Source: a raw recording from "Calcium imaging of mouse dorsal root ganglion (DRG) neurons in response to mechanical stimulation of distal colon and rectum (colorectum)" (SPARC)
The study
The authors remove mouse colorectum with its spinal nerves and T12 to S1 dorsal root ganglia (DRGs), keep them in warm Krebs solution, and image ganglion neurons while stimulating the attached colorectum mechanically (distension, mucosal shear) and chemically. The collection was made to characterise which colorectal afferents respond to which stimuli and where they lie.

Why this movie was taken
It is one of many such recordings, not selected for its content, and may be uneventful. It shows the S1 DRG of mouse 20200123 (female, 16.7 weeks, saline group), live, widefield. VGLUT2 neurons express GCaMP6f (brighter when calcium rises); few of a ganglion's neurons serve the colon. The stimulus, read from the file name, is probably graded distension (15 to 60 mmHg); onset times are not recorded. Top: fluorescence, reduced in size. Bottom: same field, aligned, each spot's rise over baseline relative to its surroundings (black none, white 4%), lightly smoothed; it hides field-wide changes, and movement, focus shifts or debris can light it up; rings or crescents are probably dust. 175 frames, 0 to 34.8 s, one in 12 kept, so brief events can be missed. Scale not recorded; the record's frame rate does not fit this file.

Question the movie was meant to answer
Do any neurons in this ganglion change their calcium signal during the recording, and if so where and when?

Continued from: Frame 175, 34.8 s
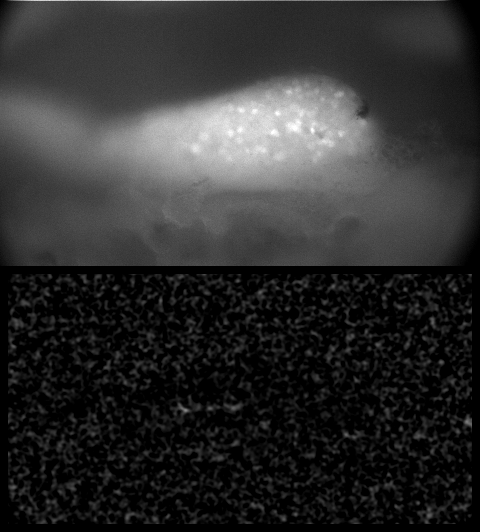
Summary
This S1 ganglion holds sensory neuron somata that relay pelvic signals to the spinal cord. Spikes invading a soma open calcium channels and brighten GCaMP6f, and pumps and exchangers then restore rest.

The ganglion itself reports the stimulus. It jumps toward its upper margin four times, at about 5.5, 11.9, 18.3 and 24.8 s, holds for just under 5 s and slips back, with displacements of about 1:2:3:3. This fits the group's published series of 15, 30, 45 and 60 mmHg in 5 s steps [PMC6513768], although pressure was not recorded here.

One soma-sized site toward the tapering end, probably below focus, rises about 2.5% within a second of the first three steps. It recovers with a lag after the first two, stays raised between the third and fourth, and fires again near 32.2 and 34.1 s. A broader neighbour joins from the second step, about 1.6%, then 0.8 and 1.1%. Fainter patches nearby rise too.

A lower-flank neuron is active before any step and gives brief rises at irregular intervals, often a second or two apart, until about 25 s, then is silent to about 31 s and resumes weakly. Most VGLUT2 neurons show no convincing change.

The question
Yes. The smaller deep neuron is the best distension response. It is flat for the first 5 s, raised in all four steps, not scaled to displacement, and active at 24.0 to 24.6, 32.2 and 34.1 s with the ganglion at or close to rest. The broad neighbour is a probable response from the second step. The other deep patches are possible: they are weaker, but at another focal depth the same region holds compact somata that respond to distension.

The lower-flank neuron changes its calcium independently of the steps. Rises at 1.8, 9.3, 10.0, 15.2, 16.4 and 21.0 s come while the ganglion is still, so movement does not explain them. It also fires repeatedly in a shear recording of this ganglion with almost no movement.

The upper-margin flashes (5.4, 11.8, 18.4, 24.8 s) coincide with the jumps and last too briefly for GCaMP6f decay, and crescents follow position, so neither is evidence of firing. All changes are only a few percent, and the timing of each step is inferred from movement.

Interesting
First, the smaller deep neuron outlasts the stretch after the third step and fires in bursts after the fourth. Afterdischarge or sensitisation by repeated stretch could cause this. Confidence is high that it responds, moderate that it discharges afterwards. Repeating the series in reverse order with pressure logged, focused on this cell and with long rests, would separate pressure from repetition.

Second, the same site also rises early in a shear recording. Responding from the first step and to shear would make it muscular-mucosal, a class this group did not find in S1 [PMC6513768]. Confidence is low, because flow times are unknown and flow may also stretch the gut. Alternating logged shear and distension while clamping luminal pressure would test it.

Third, the lower-flank neuron may be a spontaneously firing afferent, or one serving another pelvic target. Its rises decay over about 1 s, which suits single spikes or short bursts, and confidence that it is active is high. Cutting its nerve during recording would show whether spikes start in the periphery or in the ganglion. Its silence during the fourth step could be suppression by strong stretch or chance, which repeated trials would settle.

